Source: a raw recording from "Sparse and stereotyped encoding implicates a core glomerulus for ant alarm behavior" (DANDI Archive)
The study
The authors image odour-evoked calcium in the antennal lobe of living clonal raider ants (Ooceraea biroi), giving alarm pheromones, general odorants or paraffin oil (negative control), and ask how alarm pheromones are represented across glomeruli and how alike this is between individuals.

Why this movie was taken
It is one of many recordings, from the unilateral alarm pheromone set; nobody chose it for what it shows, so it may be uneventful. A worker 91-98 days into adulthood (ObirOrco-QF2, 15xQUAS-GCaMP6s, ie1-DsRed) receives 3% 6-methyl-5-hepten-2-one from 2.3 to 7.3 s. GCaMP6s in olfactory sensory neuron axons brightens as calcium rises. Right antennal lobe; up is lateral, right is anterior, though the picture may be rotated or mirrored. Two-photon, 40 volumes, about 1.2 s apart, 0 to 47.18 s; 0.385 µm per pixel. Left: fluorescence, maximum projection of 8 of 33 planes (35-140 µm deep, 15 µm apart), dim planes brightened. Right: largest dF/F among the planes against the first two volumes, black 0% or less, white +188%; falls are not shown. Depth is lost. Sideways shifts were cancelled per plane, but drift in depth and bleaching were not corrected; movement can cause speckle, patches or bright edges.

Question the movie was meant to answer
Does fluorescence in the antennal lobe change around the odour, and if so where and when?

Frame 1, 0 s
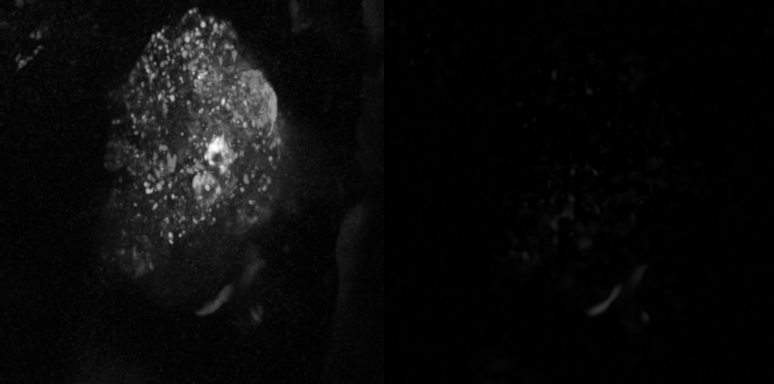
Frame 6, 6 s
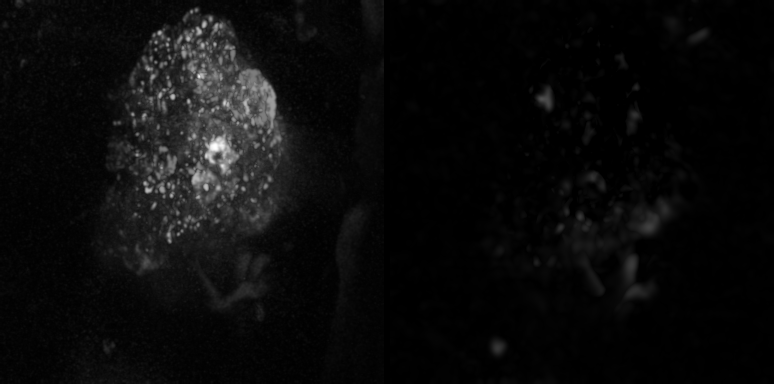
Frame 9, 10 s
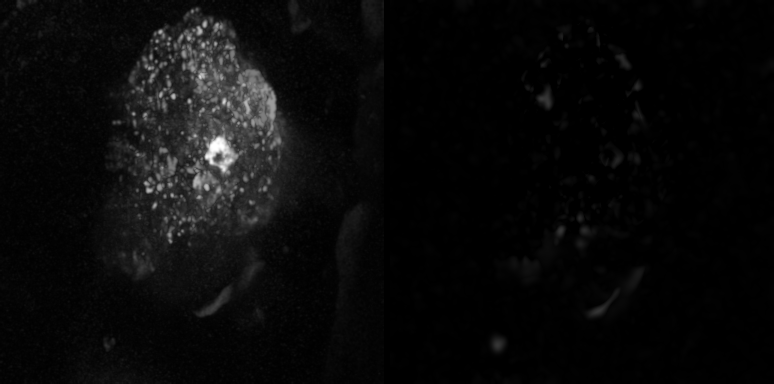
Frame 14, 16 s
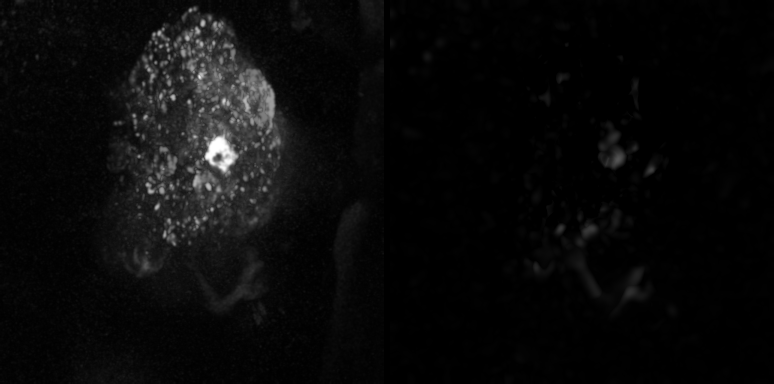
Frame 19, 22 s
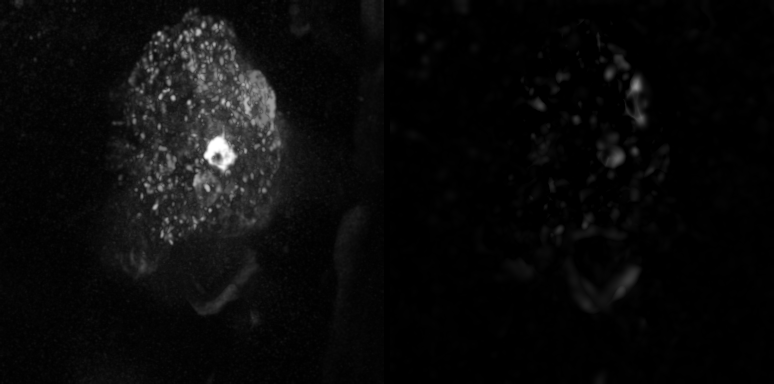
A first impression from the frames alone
One small axon-terminal territory gives the only smooth, odour-timed rise and decay. Seen: a wedge-shaped patch is absent at 4 s, clear at 5 s, strongest at 6-8 s, weaker at 10-12 s and faint by 16 s. It keeps its place and shape while the tissue medial to the lobe changes form several times. Established: calcium entering and clearing in sensory terminals gives a gradual rise and fall, whereas a change of section switches within one volume. Inference: this is input to one glomerulus, or part of one, during the ketone. The notes report the same spot in two other trials from this ant, including one with a different alarm compound, so it may be a shared alarm channel or a response to the air pulse.

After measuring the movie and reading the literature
One small smell-input spot responds during odour
In one ant's smell centre, a small patch of nerve endings lit up about two seconds into an alarm-odour puff and then faded, in 3 of 3 recordings from this ant with two different odours, but it was not found in 3 recordings from other ants.

What is missing comes first: no paraffin-oil or general-odorant trial of this ant was available, and the depth planes are collapsed. Whether the response is specific to odour, or to alarm odours, is untested here.

The antennal lobe is where an ant's smell neurons end, sorted into small balls called glomeruli. The first reader saw one wedge brighten and fade around a five-second puff of 6-methyl-5-hepten-2-one. The wedge is real. It sits at 1.2% above baseline for four volumes, is at 27% by 4.8 s, peaks at 43% at 7.3 s, and is down to 8% by 15.7 s; the surrounding tissue stays at or below 5%. Raw fluorescence rises too. A wedge of similar shape appears in the same volume in 3 of 3 recordings of this ant, two with the ketone and one with 4-methyl-3-heptanone. Among 33 possible onset times, the odour-timed one gives the largest step in the lobe in all three, always at the wedge, although in one movie only by 18.3 to 18.1.

Movement is the main rival. Texture loss does correlate with the wedge (0.51, 0.21, 0.65), but this largely goes when the reference volumes are left out (0.26, -0.28, 0.18). The spot reads 8-19% again during later movement, mostly with its surroundings. Those section changes switch quickly and give no comparable step at the wedge. The panel takes the largest change among eight planes, which may have shaped the outline but is unlikely to make the time course, since the raw panel shows it too.

The best reading is evoked calcium in sensory endings of one small glomerulus in this ant. That it is a glomerulus is inferred from the driver line and the size. The patches for the two odours lie within 2-4 um, with modest overlap, so two abutting glomeruli remain possible. An air-pulse response is made less likely by the published rig, with constant carrier air and paraffin-oil screening.

'Only' is a little strong: a weak medial patch and a late, lasting central rise are also present. The shared alarm channel is not supported: no matching patch was found in 0 of 3 other-ant movies, two with the same ketone, though coarse depth sampling makes that absence weak.

The source paper could not be opened; its title states sparse, stereotyped coding. The nearest paper opened, PMC11265976, reports few responding glomeruli, six of them reliable for alarm pheromones. What is left as new is at most the place of one patch in one ant.

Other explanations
1. Movement in depth, including a stimulus-locked twitch (about 5%). For: r 0.51, 0.21, 0.65 between texture loss and wedge; wedge reads 8-19% during later movement; collapsed planes forbid the proper control. Against: r falls to 0.26, -0.28, 0.18 without the reference frames; texture at frame 9 is 0.77 and at frame 10 is 0.90 while the wedge simply declines; no placebo onset after frame 6 produces a comparable step at the wedge.
2. Response to the air pulse or vehicle (about 7%). Untested here. Against: a follow-up paper by this group describes constant carrier air, and ants confirmed to have constant baseline with paraffin oil; heptanone gave a larger, longer response, from single trials.
3. Spontaneous event (about 1%): same onset volume in 3 of 3 trials.
4. Projection artefact: the right panel takes the largest dF/F of 8 planes, which biases values upward and can merge patches from different depths. It may have shaped the wedge outline, and it could hide a response in one of the 25 planes left out. It is unlikely to create the time course, because the raw left panel rises too and other tiles under the same operation score at most 2.4. No averaging over time was applied by the movie makers.
5. Bleaching, saturation, repeated frames: excluded. The wedge rises, raw levels are below 80, and no identical consecutive frames were found.
6. A shared alarm channel: not supported. No non-alarm odorant tested, and 0 of 3 other-ant movies.

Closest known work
Nearest opened: PMC11265976, same group and method. Few regions respond to 4-methyl-3-heptanone (median 2 in old ants, 4 in young), and six glomeruli (PGb, PGa, G1-G4) respond reliably and are matched by position and shape; the caption suggests Figure 3A shows them. Same: small, sparse, odour-timed sensory responses. Different: its alarm panel is 4-methyl-3-heptanone and 4-methyl-3-heptanol, not the ketone here, and I could not match the wedge to a named glomerulus. Left as new: at most the position of one patch in one ant that answers both ketones, which the unopened source may already show.
PMC10334690 (source): could not be opened.
PMC9941220 (opened by keyword): alarm chemistry and behaviour; no antennal-lobe imaging passage found.
PMC2841603 (not opened; abstract opening): calcium imaging of aliphatic odorants in Camponotus fellah.
PMC13733831 (abstract only): spontaneous calcium events in pupal sensory neurons.

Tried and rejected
Neighbouring-plane control: impossible, planes are collapsed. Local texture correlation replaced it and does detect the known section changes (0.15-0.23).
Placebo onsets: run; frame 5 wins in 3 of 3 same-ant movies, but only 18.3 against 18.1 in rec_16002660.
Texture loss as the cause: weak positive correlation, reported above.
Same region in other ants: best upper-left scores 1.3, 1.4 and 0.4; the same score does find the 4-methyl-3-hexanol response in rec_15996522 (103 at onset frame 7). The box is approximate, because ants were not registered.
Central glomerulus as a second odour response: late, no decay, about 20% of pixels saturated, in both ketone trials and not clearly in the heptanone trial; unexplained.
Paraffin oil and general odorants: not available.

